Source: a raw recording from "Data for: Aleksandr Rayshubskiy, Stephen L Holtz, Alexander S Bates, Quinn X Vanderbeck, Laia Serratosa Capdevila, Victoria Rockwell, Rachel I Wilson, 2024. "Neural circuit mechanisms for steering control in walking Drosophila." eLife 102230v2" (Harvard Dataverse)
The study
The paper concerns neural circuits that control steering in walking Drosophila. This deposit holds 177 two-photon trials of the central complex, from four experimental and four control flies. Labels suggest that pump puffs (presumably ATP) were meant to activate P-EN1 neurons through the ATP-gated channel P2X2 while E-PG compass neurons were imaged.

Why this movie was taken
It is one control trial, inferred to carry P2X2 without the P-EN1 driver, in a living fly inferred to be tethered on a ball. It was not chosen for its content and may be uneventful. Top: green, inferred GCaMP6f in E-PG neurons (calcium); magenta, red detector, source unknown. Bottom: green dF/F of the same field, black-red-yellow-white for 0 to 1.6, relative to each pixel's 20th percentile. The neuropil is not named; orientation and pixel size are unknown. 250 frames, 0.2421 s each, cover 60.5 s. Inferred puffs: 2.7, 4.3, 4.5, 4.7, 4.9, 7.4, 7.6, 7.8, 8.0, 11.9, 12.2, 12.4, 12.6, 23.5, 35.7, 43.6, 52.0, 58.4 s. Each frame averages 3 volumes of 16 planes, so depths overlap; smoothed, no motion correction, so brain movement can change dF/F. Walking is not shown.

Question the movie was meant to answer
Without the P-EN1 driver, does the green signal change over time, where, and is any change related to the puffs?

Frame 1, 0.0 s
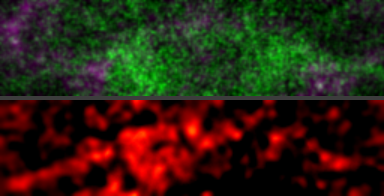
The tissue is central-complex neuropil in a living fly, where E-PG neurons act as an internal compass. In other work, each E-PG cell links a wedge of the ellipsoid body to a glomerulus of the protocerebral bridge. Recurrent excitation and broad inhibition keep one group of cells active as a "bump" encoding heading, which appears as one bump in the ellipsoid body and as paired bumps across the bridge (PMC5440168). P-EN1 neurons, driven by turning signals, feed E-PGs with an angular offset and push the bump around. ATP puffs should excite only cells carrying P2X2, so without the P-EN1 driver the compass should not be forced to shift, barring leaky expression or mechanical effects.

No puff has arrived yet, so any activity now is spontaneous or driven by the fly's own behaviour. E-PG processes fill two broad territories with GCaMP6f signal, flanking a darker centre and joined by an arc along the lower edge of the field. This looks more like part of the ring-shaped ellipsoid body, seen obliquely and cut off below, than like a row of bridge glomeruli. Calcium is clearly above each pixel's low reference level mainly in one territory, with weaker patches to either side. The other is bright yet much of it sits near reference, suggesting dense indicator or steady calcium rather than a current rise. This asymmetry is probably a compass bump, but one noisy, depth-averaged frame cannot exclude brain movement.

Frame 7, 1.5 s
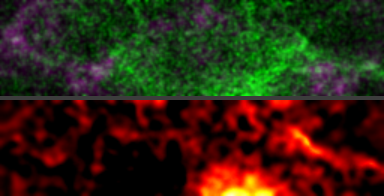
A group of E-PG processes at the inner, lower edge of the second territory becomes strongly active without any puff, the first of which is still over a second away. GCaMP6f signal begins rising there at about 0.7 s and climbs through 1.5 s, while the first territory falls to reference. The red-channel landmarks stay roughly in place, so a local calcium rise fits better than bulk brain movement. This is probably the compass bump settling on a new heading, perhaps as the fly turns, with inhibition silencing the other E-PGs. No patch is seen travelling between the two sites, so the bump may have jumped or passed outside the imaged region.

A thin streak along the territory's outer border also strengthens, either an active neurite or a sharp edge shifting slightly. The initial elevation largely faded within one frame as fine processes sharpened, so my earlier bump reading is less secure and may partly reflect movement.

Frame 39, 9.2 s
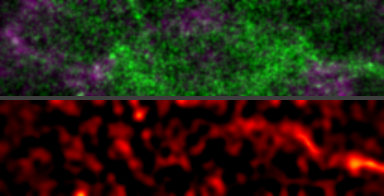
The E-PG population now moves its activity along the lower arc: a bump ignites near the midline and sweeps into the second territory. The first patch has gone by 2.7 s and the tissue stays quiet until about 5.1 s. GCaMP6f dF/F then saturates just on the first territory's side of the midline by 5.6 s, and the patch slides steadily outward through 6.1 and 6.6 s to lie within the second territory at 6.8 s. It collapses by 7.0 s and the arc is near reference at 8.5–9.2 s. The ordered positions suggest neighbouring E-PGs were recruited in turn, probably as the fly turned. By 6.6 s the first territory sits near reference, consistent with inhibition across the compass.

Puffs do not explain this consistently. The bump starts within about 0.4 s of the last puff in the 4.3–4.9 s burst, yet nothing rises after the 2.7 s puff or in the second after the 7.4–8.0 s burst, and the first patch needed no puff.

The tissue shifts briefly around 5 s but is back in place by 5.6 s, so movement cannot produce the sweep. The outer-border streak appears both with the patch and without it, so it probably mixes active neurite with slight movement.

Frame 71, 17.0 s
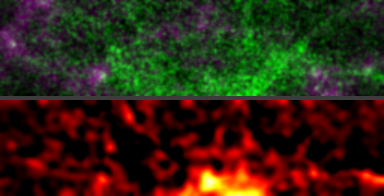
The E-PG processes along the lower edge near the midline fire again in separate, brief episodes. A faint rise nearer the first territory at 10.4 s is followed by a modest patch near the midline at 10.9–11.4 s, before any puff in the coming burst, and calcium is near reference by 11.9 s. GCaMP6f dF/F then rises from 12.8 s and saturates the display by 13.1 s. The patch edges toward the second territory until 13.8 s, then weakens and falls back across the midline at 14.1–14.6 s, is gone at 15.8 s, and a somewhat weaker patch returns at 17.0 s. The tissue shifts during the burst but is back in place by 12.8 s, so a real calcium rise is likelier than movement.

The 13.1 s surge starts within about a quarter of a second of the last puff in the 11.9–12.6 s burst, much as the 5.3 s patch followed its burst, so a mechanical or leaky-channel effect is possible for those two. The 7.4–8.0 s burst was followed by no such surge, however, and the 17.0 s return comes over four seconds after any puff, so the compass can do this unprompted. Probably the bump swings repeatedly through this sector as the fly turns.

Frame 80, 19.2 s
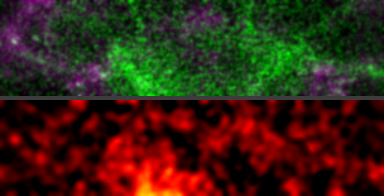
The E-PG population now hands its activity from one territory to the other. The lower-edge patch beside the second territory intensifies and saturates the dF/F display from 17.5 to 18.0 s, while much of the first territory sits near reference. By 18.5 s it has weakened and the first territory's lower edge has joined it. By 19.0 s calcium is concentrated there and the second territory has dropped back, and at 19.2 s the patch is fading and broader. Brain movement cannot easily explain this reciprocal exchange, as the red landmarks shift only slightly.

This is the first visible crossing, probably the compass bump moving as the fly turns. The overlap at 18.5 s could also be old calcium decaying while a new site ignites, so a jump remains possible. The last puff was at 12.6 s, so the shift appears unprompted.

The outer-border streak brightens and fades with the patch, and a faint arm joins them at 17.7 s, so it may be partly active neurite rather than only a moving edge.

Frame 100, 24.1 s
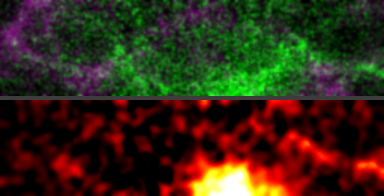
The E-PG population falls quiet, stirs weakly on both sides of the midline, then produces one of the strongest surges so far. The first territory's activity moves up from the lower edge into its interior as it fades at 19.4–19.9 s, and dF/F is low and patchy at 20.9 s, so the bump has probably weakened or moved round to a part of the array that is dim or unimaged. Calcium returns at the lower edge near the midline at 21.1–21.6 s and spreads into the first territory at 21.9–22.1 s. By 22.4 s it lies beside the second territory instead, and it is gone at 23.3 s. This weak to-and-fro comes about nine seconds after the last puff, so it is probably driven by the fly's own turning.

By 24.1 s, about 0.6 s after the 23.5 s puff, the sector beside the second territory saturates the display while much of the first territory sits near reference. This is the third strong rise soon after a puff, making an indirect effect more plausible: the puff may startle the fly into turning, or leaky P2X2 may excite cells. Chance remains possible, given the unprompted episodes. The outer border also lights up and red landmarks shift slightly, so movement may contribute, though the broad GCaMP6f brightening suggests real calcium.

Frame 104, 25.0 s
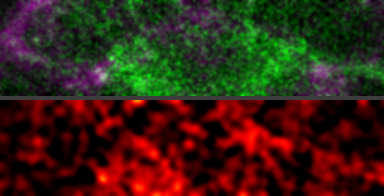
The E-PG population gives up its strong activity beside the second territory and again shifts toward the first. GCaMP6f dF/F falls steeply from 24.1 to 24.5 s, then at 24.8 s the old patch is nearly gone while the first territory's lower edge rises, with weaker spots between. By 25.0 s that rise is already dimmer, alongside diffuse, modest calcium higher in the second territory.

This repeats the direction of the 18.0–19.0 s exchange, but the arriving activity is weaker and broader. The bump is probably moving as the fly turns, with much of it outside the imaged strip. Because the earlier exchange came without a recent puff, the 23.5 s puff need not have caused this one.

Fine neurites become visible above the territories at 24.3–24.5 s, suggesting slight depth movement, but that would not readily produce opposite changes in the two territories. The outer-border streak again fades with the patch, leaving its origin unresolved.

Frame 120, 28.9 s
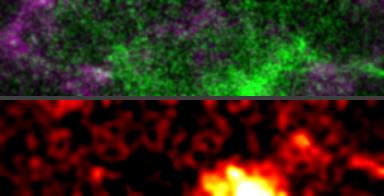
The E-PG population stays weakly active for nearly three seconds, then switches strongly back to the second territory's side without a puff. From 25.0 to 27.7 s, modest, patchy calcium lingers mainly in the first territory, so the bump is probably weak here or largely outside the imaged strip. By 28.2 s the lower edge near the midline has ignited, and by 28.9 s its GCaMP6f dF/F saturates the display, with the peak slightly closer to the second territory. Much of the first territory drops to reference, as expected if recurrent excitation builds one bump while inhibition silences the rest.

This surge starts over four seconds after the 23.5 s puff and looks comparable to the post-puff ones, weakening the case that they needed a puff. A turn by the fly is a likelier cause, though walking is unseen.

At 27.0 s the outer-border streak brightens without the patch, while a fine neurite sharpens above the first territory, so movement probably contributes to the streak.

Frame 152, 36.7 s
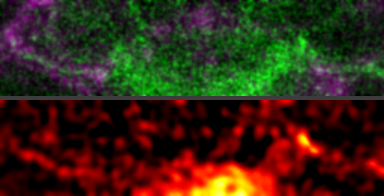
The E-PG population completes another unprompted cycle, then ignites again around the 35.7 s puff. The patch beside the second territory weakens by 30.1 s and is gone by 31.6 s. By 32.8 s, over nine seconds after any puff, it saturates the dF/F display again while much of the first territory sits near reference. It then crosses: calcium spans the midline at 33.5 s, lies just on the first territory's side at 33.8 s, and moves outward along that territory's lower edge through 34.3 s as it fades. The positions follow in order, so this is a sweep of the bump, probably as the fly turns.

The next surge is already rising near the midline in the view that contains the 35.7 s puff, and it saturates by 36.0–36.4 s just on the second territory's side. By 36.7 s it has passed its peak and spreads across the midline into the first territory. This is the fourth rise close to a puff, so startle or leaky P2X2 remains possible, but its start is not clearly later than the puff, and similar surges arise unprompted. Streaks brighten along both outer borders, so movement may exaggerate the breadth.

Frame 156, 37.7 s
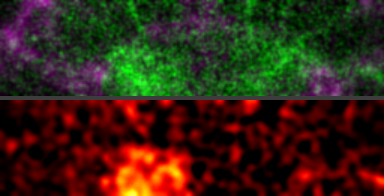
The E-PG population now carries its activity across the midline in a visible sweep, from the second territory's side into the first. GCaMP6f dF/F peaks just on the second territory's side at 36.7 s, spreads over both sides at 36.9 s, centres near the midline at 37.2 s, and sits within the first territory by 37.4 s. It then advances only slightly by 37.7 s, still strong, while the second territory's lower edge drops to near reference. Red-channel landmarks shift too little to produce this.

Active intermediate positions make a jump less likely than I allowed at 19.2 s, and the breadth at 36.7 s may partly be a bump in transit, smeared by slow calcium decay. Probably turning signals shift E-PG excitation to neighbouring cells while inhibition silences those behind. A single patch crossing the midline hints at an ellipsoid-body arc, though the cropped field cannot settle this. The sweep follows the 35.7 s puff by one to two seconds, so a startled turn is possible, but the 18–19 s crossing needed no puff.

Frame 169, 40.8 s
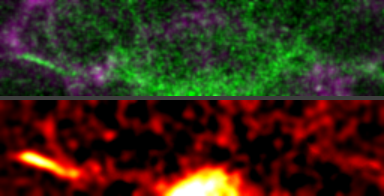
The E-PG population lets its activity climb into the first territory as it dies away, then builds a bump at the lower edge that shifts back toward the midline, the reverse of the last sweep. GCaMP6f dF/F dims from 37.7 s, and the fading patch moves from the lower half into the interior by 38.4–38.9 s before going at 39.4 s. Continuing in the direction of the sweep, the bump was probably still travelling round a curved array toward a part that is dim or unimaged, although weakening is also possible. The second territory's lower edge stays near reference at 38.1–38.6 s, so inhibition may have persisted.

At 39.8 s calcium returns weakly along the first territory's lower edge. It strengthens closer to the midline at 40.3 s and saturates the display there at 40.8 s, almost five seconds after the last puff, so no puff is needed. Opposite travel directions fit a heading signal following turns both ways, though walking is unseen.

A thin process beyond the first territory's outer border brightens at 40.6–40.8 s together with the patch, while the landmarks hold still. It is probably an active neurite of the same E-PG cells; in other work these send axons out of the ellipsoid body to the bridge and the gall (PMC5440168).

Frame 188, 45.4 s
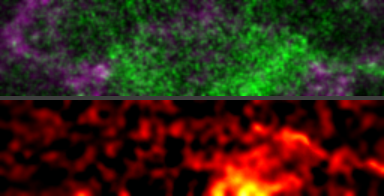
The E-PG population lets its midline bump shrink and slip toward the first territory's side at the very edge of the field, goes nearly quiet, then ignites across the second territory. GCaMP6f dF/F still saturates at 41.3 s, drifts slightly toward the first territory by 41.8–42.0 s, is weaker by 42.3 s and shrinks to an edge spot by 43.2 s, so this decline precedes the 43.6 s puff. The bump probably slid below the imaged strip or weakened.

At 44.0 and 44.7 s the second territory shows little sustained calcium. A patch starts at its lower edge by 44.9–45.2 s, and by 45.4 s it brightens up to its outer border, while most of the first stays near reference. This activity is broader and less peaked than earlier patches. It starts over a second after the puff, later than the roughly half-second responses, which fits direct leaky-P2X2 drive poorly. A turn, spontaneous or startled, is likelier.

The thin process beyond the first territory peaks at about 41.6 s and fades slightly later than the patch, which fits declining activity in a connected neurite better than depth drift. Movement may still exaggerate the second territory's bright rim.

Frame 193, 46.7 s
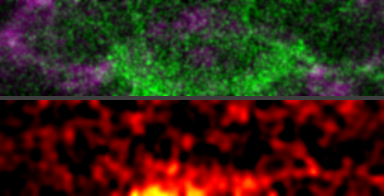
The E-PG population builds its second-territory activity into a concentrated bump, then carries it back across the midline into the first territory. GCaMP6f dF/F saturates by 45.7 s, when the first territory's lower half is near reference, so the broad activity I described at 45.4 s was the rising phase of an ordinary peaked bump. The peak edges toward the midline through 45.9 and 46.2 s, dims by 46.4 s, and is strongest at the first territory's lower edge by 46.7 s, with a weaker tail reaching back across the midline.

This is another second-to-first crossing, slow at first, then covering much of the distance in one frame. The dip suggests the bump passed partly below the imaged strip, though a fading patch and a new ignition remain possible. Red landmarks shift little. The transfer comes about three seconds after the 43.6 s puff, so a turn is likelier than direct puff drive.

The outer-border streak and a process beyond it fade as the patch weakens, consistent with active neurites, though movement may contribute.

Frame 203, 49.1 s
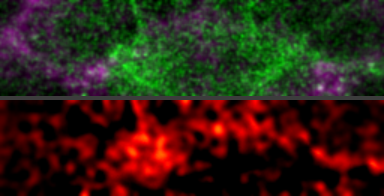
The E-PG population completes the crossing and builds a bump in the first territory, which then moves up from the lower edge into the territory's interior as it weakens. GCaMP6f dF/F strengthens through 47.1 and 47.4 s while the tail across the midline drops toward reference, as expected if recurrent excitation sharpens the new site and inhibition silences the old one. Activity reaches deeper into the territory at 47.9 s, falls sharply by 48.4 s, and by 49.1 s persists only as a modest patch inside, with the lower edge near reference.

This repeats, more strongly, the climb into the interior at 38–39 s and the weaker one at 19.4–19.9 s. It probably reflects the bump advancing along a curved array of E-PG wedges, which supports the ellipsoid-body reading. No puff falls in this interval, so a turn is the likelier drive.

By 49.1 s the fine neurite above sharpens, midline red landmarks blur and weak signal appears along the second territory's upper part. Depth movement may therefore exaggerate the late upward shift, but the recurrence after earlier sweeps makes it an unlikely sole cause.

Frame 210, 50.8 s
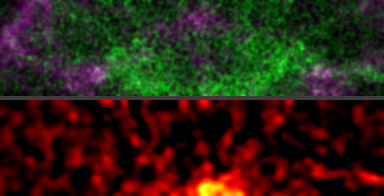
The E-PG population rebuilds its activity in the first territory, then carries it down and back to the midline, reversing the 46–48 s journey. The modest patch is lost by 49.3 s and only weak, scattered calcium remains at 49.6 s. By 50.1 s GCaMP6f dF/F is again broadly raised in that territory's lower half. It shifts lower at 50.3 s, hugs the edge and extends toward the midline at 50.5 s, and concentrates just on the second territory's side by 50.8 s, leaving the first territory weak and patchy.

The successive positions suggest neighbouring E-PGs were recruited in order as those behind fell silent, probably during an opposite turn. Retracing a curved path modestly strengthens the ellipsoid-body reading. The last puff was about seven seconds earlier, so none is needed.

The loss at 49.3 s is abrupt while border streaks shift, so depth movement may have briefly hidden the bump. The spot on the first territory's outer border at 50.3 s is similarly suspect, but the ordered crossing is not easily explained by movement.

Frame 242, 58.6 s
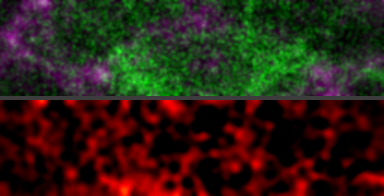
The E-PG population carries its bump on into the second territory, turns it round and sweeps it back into the first, straddling a puff. GCaMP6f activity lies beside the second territory at 51.3–51.5 s, is already moving toward the midline at 51.8 s, before the 52.0 s puff, and spans it as the puff arrives. It lies within the first territory by 52.5–52.7 s, leaving the second near reference, and at 53.5 s only diffuse, low calcium remains. The reversal started without the puff, and no new surge follows it. Modest activity inside the first territory at 54.7 s fades by 55.9 s; the bump is probably weak or outside the imaged strip.

At 56.4 s, over four seconds after the puff, a patch ignites near the midline and edges toward the second territory by 57.1–57.3 s, saturating the display while much of the first territory sits near reference. It collapses at 57.6 s and the first territory's lower edge is active at 57.8 s, with interior activity at 58.1 s. This is another second-to-first transfer, so fast that a sweep and a jump cannot be told apart, and it is over before the 58.4 s puff. That puff is too recent to judge.

The outer-border streak is bright at 54.7–55.9 s without the patch, so it is not simply part of the bump.

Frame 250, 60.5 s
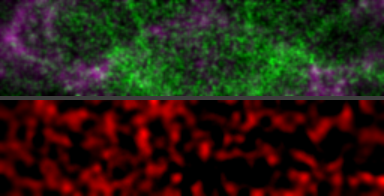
The E-PG population holds modest activity in the first territory for about a second, then falls quiet as the recording ends. GCaMP6f dF/F strengthens along the lower edge at 58.8 s, dims at 59.3 s, and returns slightly nearer the midline at 59.5–59.8 s without reaching earlier peaks. By 60.3 s it is gone, and only weak, scattered calcium remains at 60.5 s. The bump has probably weakened or left the imaged strip, with no onward sweep seen. The 59.3 s dip could be slight depth movement, since fine neurites and the outer-border streak vary from view to view.

The 58.4 s puff was thus followed by no strong surge beside the second territory, unlike several earlier puffs. Activity was already in the first territory by 58.6 s, so the puff need not have caused it. Across the trial, puffs have no consistent effect in strength, place or delay, and comparable surges arise without them. That favours self-driven compass activity, though occasional startle or leaky P2X2 effects cannot be excluded.

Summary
In other work, E-PG neurons form the fly's compass: recurrent excitation and inhibition maintain one calcium bump, and P-EN turning signals shift it around the ellipsoid body (PMC5440168). Here GCaMP6f dF/F behaves like such a bump passing through a partial view of a ring-shaped neuropil with a darker centre, probably the ellipsoid body seen obliquely with its lower arc cut off. Strong activity appears beside the second territory or near the midline at 1.5, 5.6–6.8, 13.1, 17.3–18.2, 24.1, 28.9, 32.8, 36.0–36.4, 40.8, 45.7 and 56.9–57.3 s, with quiet intervals between. The clearest sweeps into the first territory come at 33.5–34.3, 36.7–37.9, 46.2–47.4 and 51.5–52.7 s; ordered travel the other way comes at 5.3–6.8 and 50.1–51.3 s. During several peaks the opposite territory falls near reference, consistent with inhibition. Modest activity in the first territory dies away by 60.3 s. Turning by the fly probably drives these shifts, but walking is unseen.

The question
Partly answered. E-PG calcium clearly changes over time, mainly along the lower arc joining the two territories. A puff relationship is not established. Of nine single puffs or bursts, four were accompanied by a strong rise starting within about half a second (5.3, 12.8, 23.7 and 35.7 s), against one or two expected by chance; this is borderline, and the 35.7 s rise is not clearly later than its puff. The other five were not, and nine other rises start without a recent puff, the first preceding every puff. Changes after puffs share no common place or direction, whereas in one trial with P2X2 in P-EN1 neurons the bump was displaced in the same way after all four puffs, though it stood in the same place before each. One trial with frequent spontaneous activity cannot exclude startle, mechanical effects or leaky P2X2. In-plane movement is too small to produce the ordered sweeps; depth movement could alter some intensities.

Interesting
First, transfers from the second territory into the first outnumber the reverse: seven (18, 24.8, 34, 37, 47, 52 and 57.8 s) against about four journeys toward the second or back to the midline (5.3–6.8, 22.1–22.4, 39.8–40.8 and 50.1–51.3 s). This could reflect a turning bias, or return paths round the dim or unimaged part of the ring. Confidence is low; ball rotation and imaging the whole ring would test it.

Second, after entering the first territory the patch repeatedly climbs from the lower edge into the interior as it fades, at 19.4–19.9, 37.4–38.9 and 47.9–49.1 s, and it came back down at 50.1–50.8 s. Apparent fading is therefore probably, at least in part, the bump travelling on round a curved array. Confidence is moderate because depth also shifted; separate-plane imaging mapped onto E-PG wedges would test it.

Third, a thin process beyond the first territory brightens when the bump sits near the midline, weakly at 5.6–6.1 and 36.4–37.2 s and strongly at 40.6–43 s. It is probably an active neurite of the E-PGs then in the bump. Its timing is fairly certain, its identity is not; tracing it in an anatomical stack would settle this.

